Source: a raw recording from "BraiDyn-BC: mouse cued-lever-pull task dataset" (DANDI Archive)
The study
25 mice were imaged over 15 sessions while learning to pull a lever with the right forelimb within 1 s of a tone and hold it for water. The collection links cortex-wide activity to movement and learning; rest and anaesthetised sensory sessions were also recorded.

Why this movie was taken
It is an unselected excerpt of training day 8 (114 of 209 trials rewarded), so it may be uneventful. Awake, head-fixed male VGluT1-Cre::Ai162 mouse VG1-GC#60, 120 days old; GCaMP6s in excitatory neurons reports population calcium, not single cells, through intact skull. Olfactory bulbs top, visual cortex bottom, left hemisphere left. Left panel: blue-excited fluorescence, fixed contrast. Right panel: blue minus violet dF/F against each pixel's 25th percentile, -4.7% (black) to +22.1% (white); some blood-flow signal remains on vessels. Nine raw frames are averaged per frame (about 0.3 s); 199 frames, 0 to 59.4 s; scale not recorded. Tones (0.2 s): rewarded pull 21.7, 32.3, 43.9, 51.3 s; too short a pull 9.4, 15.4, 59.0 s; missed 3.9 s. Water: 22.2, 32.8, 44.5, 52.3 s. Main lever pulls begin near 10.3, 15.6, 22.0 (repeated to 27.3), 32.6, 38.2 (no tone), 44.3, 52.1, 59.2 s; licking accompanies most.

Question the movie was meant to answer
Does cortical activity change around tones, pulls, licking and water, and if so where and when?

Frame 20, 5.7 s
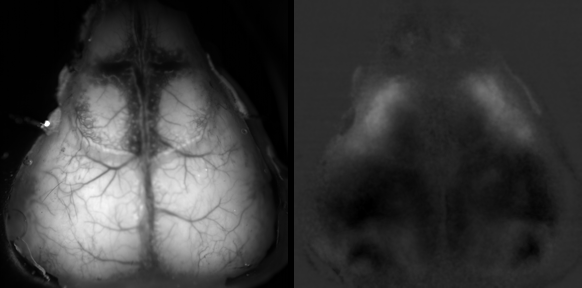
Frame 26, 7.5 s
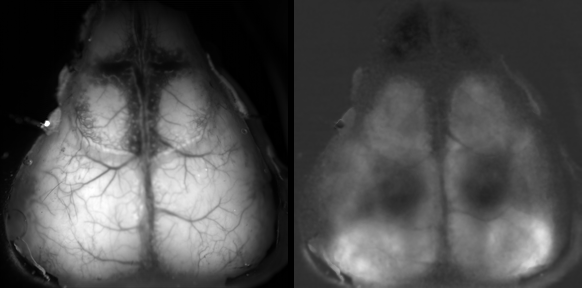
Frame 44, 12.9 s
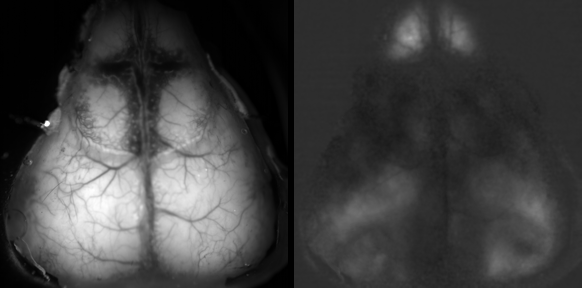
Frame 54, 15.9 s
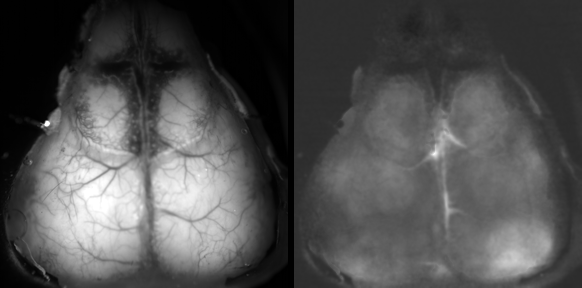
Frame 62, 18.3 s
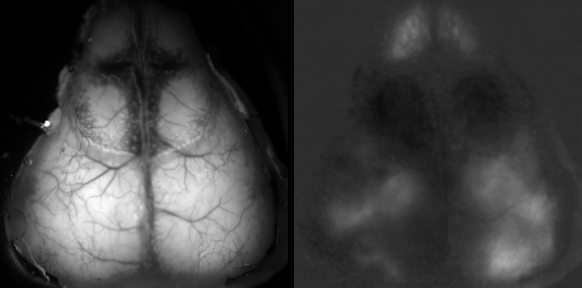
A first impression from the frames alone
Small fixed parietal nodes recur across states and can become active on one side alone. Seen: a compact right spot appears at about the same place at 4.8, 40.5, 42.3 and 53.7-55.8 s. At 42.3 s it stands alone while surrounding parietal cortex is far below baseline, and at 54.3 s it is the strongest focus in the cortex. A small left spot at about the mirror position appears at 37.2 s with little on the right, and as the stronger of a pair at 36.0 and 40.2-40.5 s. The notes treat these mainly as the remains of broad parietal activation, but the 4.8, 37.2 and 42.3 s events have no listed pull under way. Inference: they may be discrete body-part modules driven by one-sided hindlimb or trunk adjustment, or local nodes that can fire without the broad network. A right-sided spot would point to the left side of the body.

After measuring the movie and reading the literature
Two touch-cortex patches recur, sometimes unequally left-right
In one mouse, two small mirror-placed cortical patches, probably hindlimb or trunk touch areas, recurrently stood out from their surroundings, often more on one side, and under anaesthesia the left one stood out for about 4 seconds (one bout) with a weaker response on the right.

The tests that would name these patches or their cause cannot be run here: no limb was stimulated, no hindlimb was filmed, and body load has no side. The test for unusual one-sidedness was run and did not support it. The two nodes were isolated together in 3 of 53 frames, against 3.9 expected by chance shifts, and 25 of 59 other mirror pairs overlapped as little or less.

What is real is a pair of round patches at fixed places in medial parietal cortex. The right patch, at 4 of the 5 times named, is clear in the calcium-sensitive blue signal and is not a violet brightening. The cleanest event is 42.3 s: within one 0.3 s frame blue contrast rises from 0.6 to 1.7% with violet unchanged, while the neighbours and the left patch lie about 2% below baseline. Averaging and excerpting cannot produce that rise, though they blur timing and make rates unreliable. The left patch is weaker: at 36-37.2 s most of the spot comes from subtracting a violet dip, and at 37.2 s it is a streak.

The best support is the same mouse anaesthetised. The left patch, at the same registered place and size, stands out at 15.0-18.9 s, the longest isolated bout of any of 130 detecting sites in that movie. It starts about 10 s after the whisker stimulus and 3 s before the flash, and mean responses to these peak elsewhere. Yet the right patch was raised too (2.4% against 6.1%) and isolated in 4 of 14 frames, so this is graded asymmetry, seen once. Day 11 showed only short, weaker events, and 0 of 3 other mice gave a clear match.

The likeliest identity is hindlimb or trunk somatosensory cortex, inferred from the suture and a guessed scale. Awake, whole-patch activity follows load (r about 0.8-0.9), the local excess less so, and on day 11 not at all. Movement on one side remains possible for the awake events and untested.

The source paper does not describe such events. Spontaneous hindlimb motifs in anaesthetised and quietly awake mice are known (PMC7026117), as are unilateral and bilateral thalamus-linked cortical maps (PMC5328594). This is a new case of a known kind. What is left as new is one unequal, 4 s bout in one mouse; counting such bouts in full sensory-mapping sessions would test it.

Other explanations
1. One-sided hindlimb or trunk adjustment drives the awake right events (about 30%; untestable here). For: whole-centre signal follows body load in 2 s bins (r 0.87 left, 0.81 right; day 11 0.78, 0.79). Against: local contrast follows load less well (0.64, 0.38; day 11 0.11, -0.09) and load is low (0.3-0.4) at 4.8 and 42.3 s.
2. Local spontaneous event without movement (about 35% for 42.3 s; about 65% for the anaesthetised bout). Twitch, passive touch or a late stimulus effect is not excluded.
3. Blood-flow subtraction: unlikely for the right node at 4 of 5 times and the anaesthetised left; a major part of left at 36-37.2 s (about 60%).
4. Remnant or peak of broad activation: fits left at 36-40.5 s and partly right at 53.7-55.8 s; not right at 42.3 s, a new rise.
5. Vessel, skull or drift: unlikely (round, between vessels, sides differ in time).
6. Effect of 25th-percentile baseline, 0.3 s averaging and a 60 s excerpt: averaging can hide left-right order and merge short events, but cannot create a compact spot; the per-pixel baseline can shift static contrast but not the 42.0 to 42.3 s rise; the excerpt makes rates unreliable.

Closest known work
Nearest: PMC7026117 (opened in passages; McGirr 2020): voltage-dye imaging; spontaneous 'sensory motifs' matching hindlimb, forelimb and whisker templates, with frequencies associated between anaesthesia and quiet wakefulness. Same: body-part-specific spontaneous events in both states. Differs: voltage dye, one-hemisphere templates, no task, left-right balance not examined in what I read. Left as new: only the unequal left-right, 4 s bout (n = 1).
PMC5328594 (opened in passages): GCaMP maps linked to single spikes; thalamic neurons relate to unilateral and bilateral cortical signals. Differs: spike-averaged.
PMC6814845 (opened in passages): hindlimb stimulation evokes contralateral then ipsilateral S1 response. Differs: evoked.
PMC11116703 (abstract only): independent components in awake and anaesthetised mice.
Vanni & Murphy 2014 (PMC6608481, not in the open collection) and Mohajerani 2010 (title in a reference list): not read.

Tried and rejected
Violet origin: rejected for right at 4 of 5 times and left anaesthetised; not rejected for left at 36-37.2 s. Vessels and drift: rejected. Nodes unusually one-sided: not supported (3 overlaps against 3.9 expected; 25 of 59 pairs as low or lower). My first comparison with random pairs was not matched for event number and was replaced by a check. Response to whisker or flash: mean response peaks elsewhere, but the whisker stimulus also raised both nodes by 1.7 and 1.3%, and the flash lowered the left by 1.2% while its bout was fading. Three other mice: not clear, landmark search only.

